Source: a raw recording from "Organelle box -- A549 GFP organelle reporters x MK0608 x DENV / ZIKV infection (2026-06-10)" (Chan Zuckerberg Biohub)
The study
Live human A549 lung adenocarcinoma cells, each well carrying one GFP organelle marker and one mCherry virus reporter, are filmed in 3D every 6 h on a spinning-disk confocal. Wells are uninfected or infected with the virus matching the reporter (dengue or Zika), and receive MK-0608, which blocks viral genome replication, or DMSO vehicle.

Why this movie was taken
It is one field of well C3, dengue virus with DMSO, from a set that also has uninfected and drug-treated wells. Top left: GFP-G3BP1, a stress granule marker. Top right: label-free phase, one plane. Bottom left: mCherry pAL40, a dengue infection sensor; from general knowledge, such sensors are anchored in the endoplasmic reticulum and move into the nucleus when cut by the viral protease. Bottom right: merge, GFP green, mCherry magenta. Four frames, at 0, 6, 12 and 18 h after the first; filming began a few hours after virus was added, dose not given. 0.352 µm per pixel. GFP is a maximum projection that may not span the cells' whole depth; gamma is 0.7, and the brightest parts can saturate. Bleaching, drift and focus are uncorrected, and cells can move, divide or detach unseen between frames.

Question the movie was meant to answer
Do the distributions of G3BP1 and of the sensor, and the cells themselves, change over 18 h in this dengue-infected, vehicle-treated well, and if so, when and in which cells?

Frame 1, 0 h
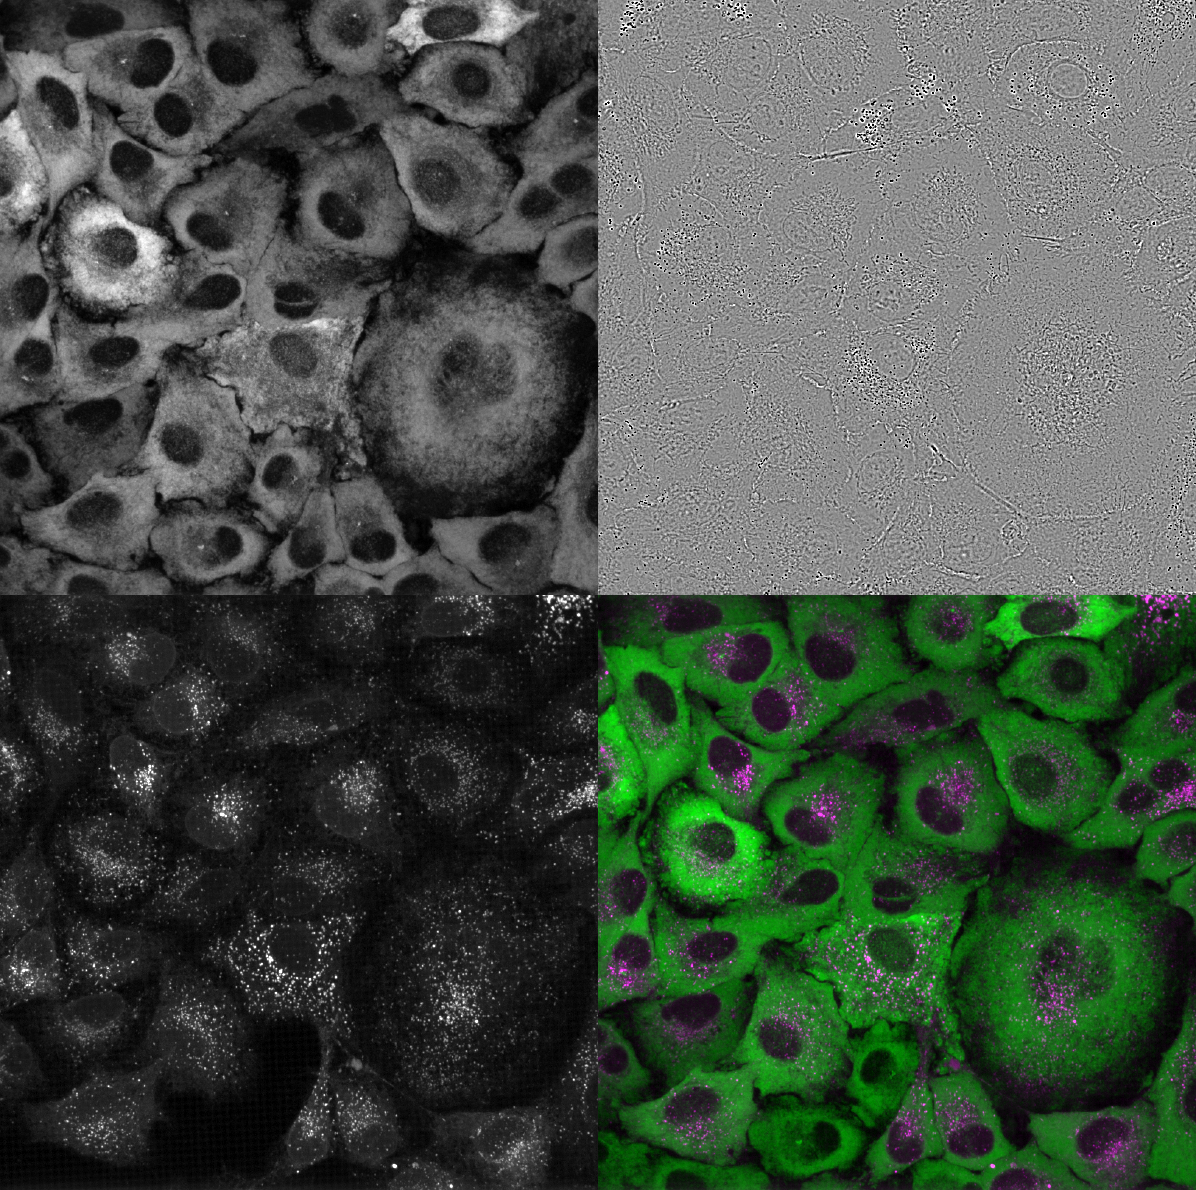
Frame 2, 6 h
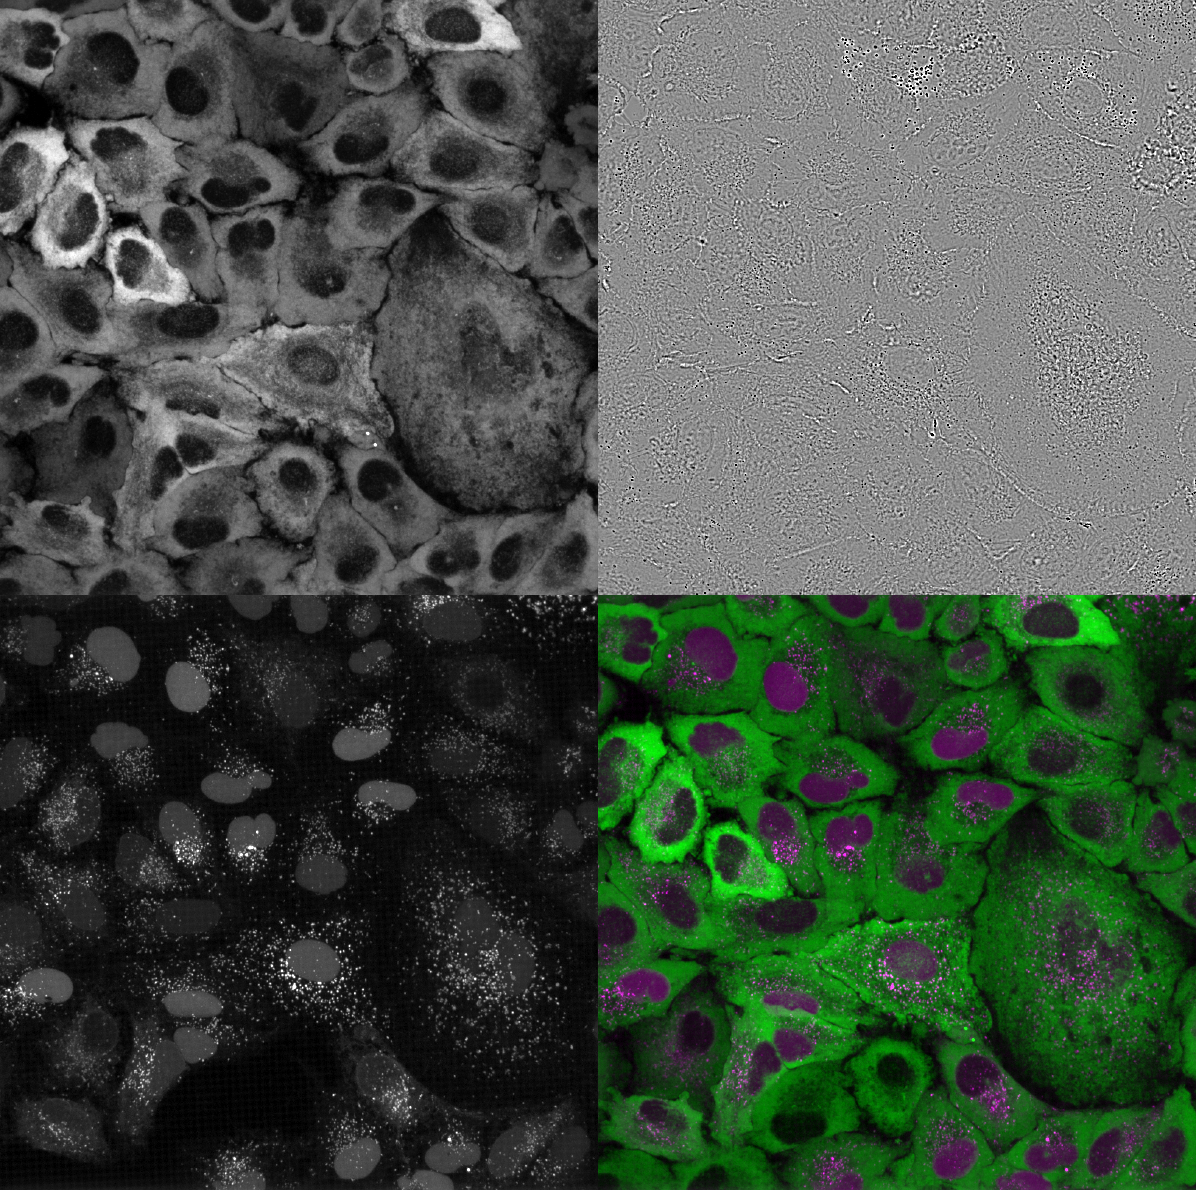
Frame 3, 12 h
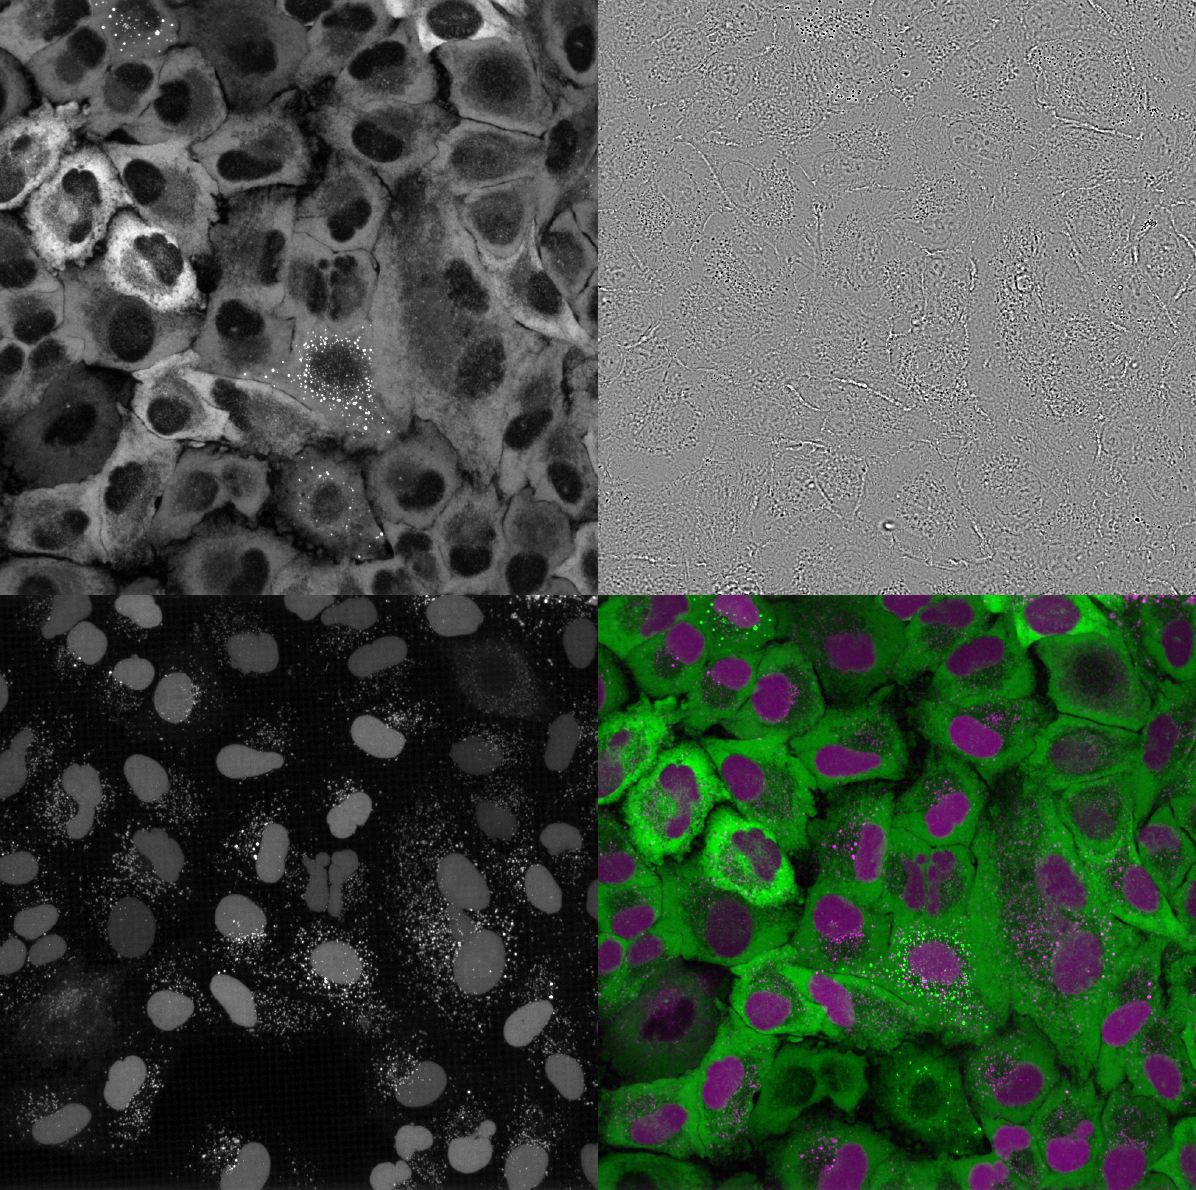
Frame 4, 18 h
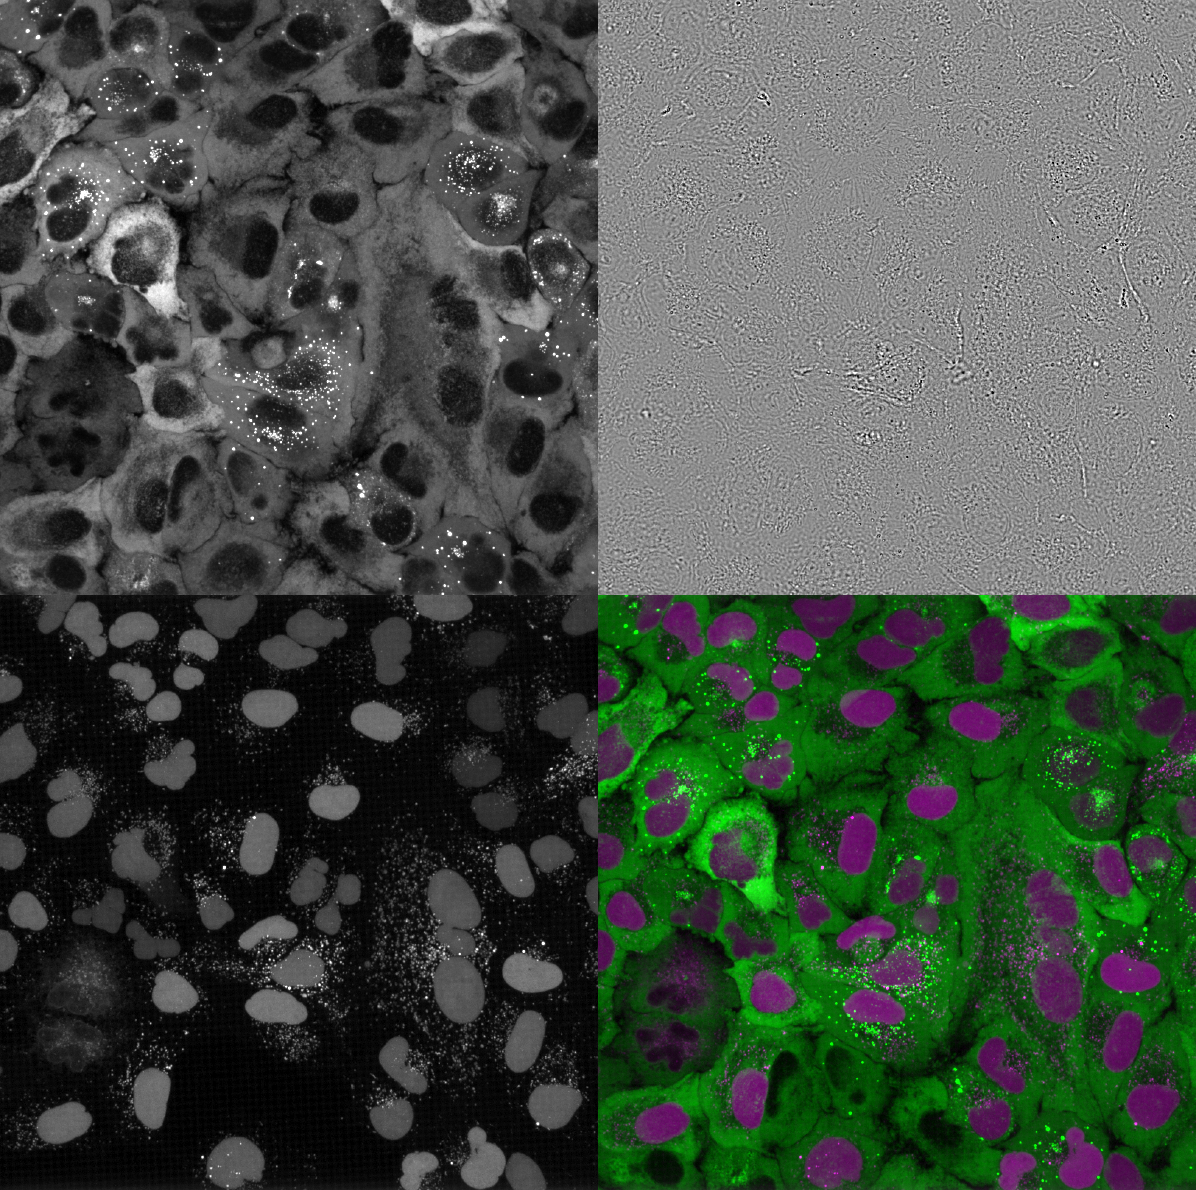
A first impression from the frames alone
Two forms of G3BP1 condensate, sometimes in one cell: scattered round granules and dense fine-grained juxtanuclear clusters. Seen: some condensates are discrete, well-separated and spread through the cytoplasm, while others are tightly packed fine grains in a patch beside or over a nucleus, clearest in one of the two cells beside the giant. In one cell above the central one they also look strip-like or elongated along a nucleus. Known: stress granules and RNase L bodies both contain G3BP1, and flaviviruses gather ER membranes next to the nucleus. Inference: the clusters could be RNase L bodies, stress granules concentrated in thick cytoplasm, or G3BP1 recruited near replication membranes. Maximum projection could also pile separate granules into a patch.

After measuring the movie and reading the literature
Dengue-infected cells show two G3BP1 clump patterns
In three fields of one dengue-infected well, a stress-granule protein gathers late as separate dots, as a dense patch beside the nucleus, or as both; the one uninfected field checked had no such patch, and what the patches are made of was not tested.

What the patches are could not be tested: no viral or granule marker, RNase L test or z-stack is available. What follows is a description with a ranked guess.

By 18 h, some cells in the dengue-infected, vehicle-treated well gather GFP-G3BP1 into condensates. Two arrangements are visible: separate round granules, and dense patches beside or over the nucleus, with some cells holding both. I measured ten patches in nine hand-picked cells across three fields of the same well. This shows that they recur there, not how common they are.

The claim of a finer grain is not supported. In the right-hand pair, grain area was 0.25 µm², two pixels, in both cells and spacing was nearly equal; the patch cell's grains were dimmer. Sampling and saturation could hide a true difference. Scattered cells there also have a crowded juxtanuclear core, so the forms grade into each other. The other two dengue fields show clearer, nearly solid masses.

The patches are not red bleed-through. Projection is a real concern. A maximum projection does not add brightness, but only 2 of 10 patches had large saturated areas, and simple arithmetic shows that about 100 crowded granules could nearly fill a mass. Crowding alone is therefore not excluded.

One uninfected field showed no such patch. Two MK-0608 fields showed no solid mass, but a few cells there bore granules, one already at the first frame and one with granules crowded beside the nucleus at 18 h. Dependence on viral replication is suggested, not shown; there is one well per condition.

Does one form become the other? One of five followed scattered cells or groups lost its granules (107 to 6) as a single mass appeared; four kept theirs. A cell with both forms kept its outer granules (39 to 47). The converting cell already had a smooth crescent by the nucleus at 12 h.

I favour one family of G3BP1 granules crowding near the nucleus (about 45%), over recruitment to the replication compartment (about 27%), projection alone (12%) or two different bodies (12%). Published results differ: G3BP1 colocalised with dsRNA in Zika-infected Huh7 cells but was not enriched in replication organelles of WNV- or Zika-infected RNase L-knockout A549. G3BP1 puncta with dengue 3'UTR RNA and RNase L bodies in dengue are known.

The record reports no result. G3BP1 granules in flavivirus infection are known; the juxtanuclear mass coexisting with them in live dengue infection was not described in the passages I read. Each paper was read only in part.

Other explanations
1. G3BP1 recruited to the replication compartment, about 27%. For: juxtanuclear, often in a nuclear concavity; some patches are smooth crescents or rings; none recognised with MK-0608 or uninfected. Against: no viral marker; patches do not coincide with sensor puncta, whose identity is unknown; in RNase L-knockout A549 with WNV/ZIKV, G3BP1 was not enriched in replication organelles.
2. Maximum-projection or sampling pile-up of separate granules, about 12% for all patches, and likely for the granular ones in main. Against: a maximum projection does not add brightness, and 2 of 10 patches have saturated areas of about 31 and 15 µm². But by arithmetic the 107 granules of the converting cell, at 0.25-0.37 µm² each, would fill 27-40 µm² if laid without overlap, against a 42-43 µm² mass (47-61% cover if placed at random), so crowding is not excluded. No projection simulation was run.
3. Two different bodies, about 12%. For: coexistence in one cell. Against: no resolvable size difference; RNase L bodies and stress granules generally mutually exclusive.
4. Aggresome or dying-cell aggregate of the GFP fusion, about 4%: compact mass by the nucleus, but bearing cells are spread and none seen uninfected.
5. Bleed-through or focus artefact, <1%.

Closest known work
Nearest: PMC10830107 (opened in part; Burke 2024). A549 with WNV/ZIKV: stress granules in 40% and 10% of cells (ZIKV Fig. 6A legend: RNase L-knockout, 24 h); G3BP1 not enriched in replication organelles. Same: cell line, G3BP1 granules in some cells. Differs: other flaviviruses, fixed; no solid juxtanuclear G3BP1 mass in passages read. Left as new: a live, juxtanuclear G3BP1 mass in dengue-infected A549 and its coexistence with scattered granules.
PMC6613768 (opened in part; Bonenfant 2019): ZIKV in Huh7, strong G3BP1-dsRNA colocalisation. Differs: virus, cell, fixed.
PMC4081823 (opened in part; Bidet 2014): DENV-2 in HuH-7, G3BP1 puncta with 3'UTR/sfRNA signal. Differs: cell, fixed, no juxtanuclear mass in passages read.
PMC7008361 (opened in part): RNase L bodies smaller and rounder than stress granules; passages read concern dsRNA.
PMC11234502 (opened in part; review): RNase L bodies sequester sfRNA in dengue, Zika, WNV. The primary preprint was not opened.
PMC13336449 (opened in part): sfRNA and RNase L bodies in DENV/ZIKV-infected A549.

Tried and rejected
First patch detector marked bright edges in all conditions; replaced. A check sizes not used: its peak filter under-counted dense patches and its fits were limited by sampling and saturation. Patch areas and shares in a check are unreliable: they report patches where none is visible (23 µm² in the converting cell at 6 h; 48 µm² in C3_6 B at 12 h; 16 µm² in main R-lower at 12 h), so my earlier statement that the C3_4 patch became more compact rests on appearance only. Cytoplasmic texture did not separate cell types (0.09-0.21 in granule cells, 0.19-0.24 in others; few boxes). Sensor-puncta correlation negative or nil. Not run: census of all cells, blinded scoring, projection simulation; few calls remained.

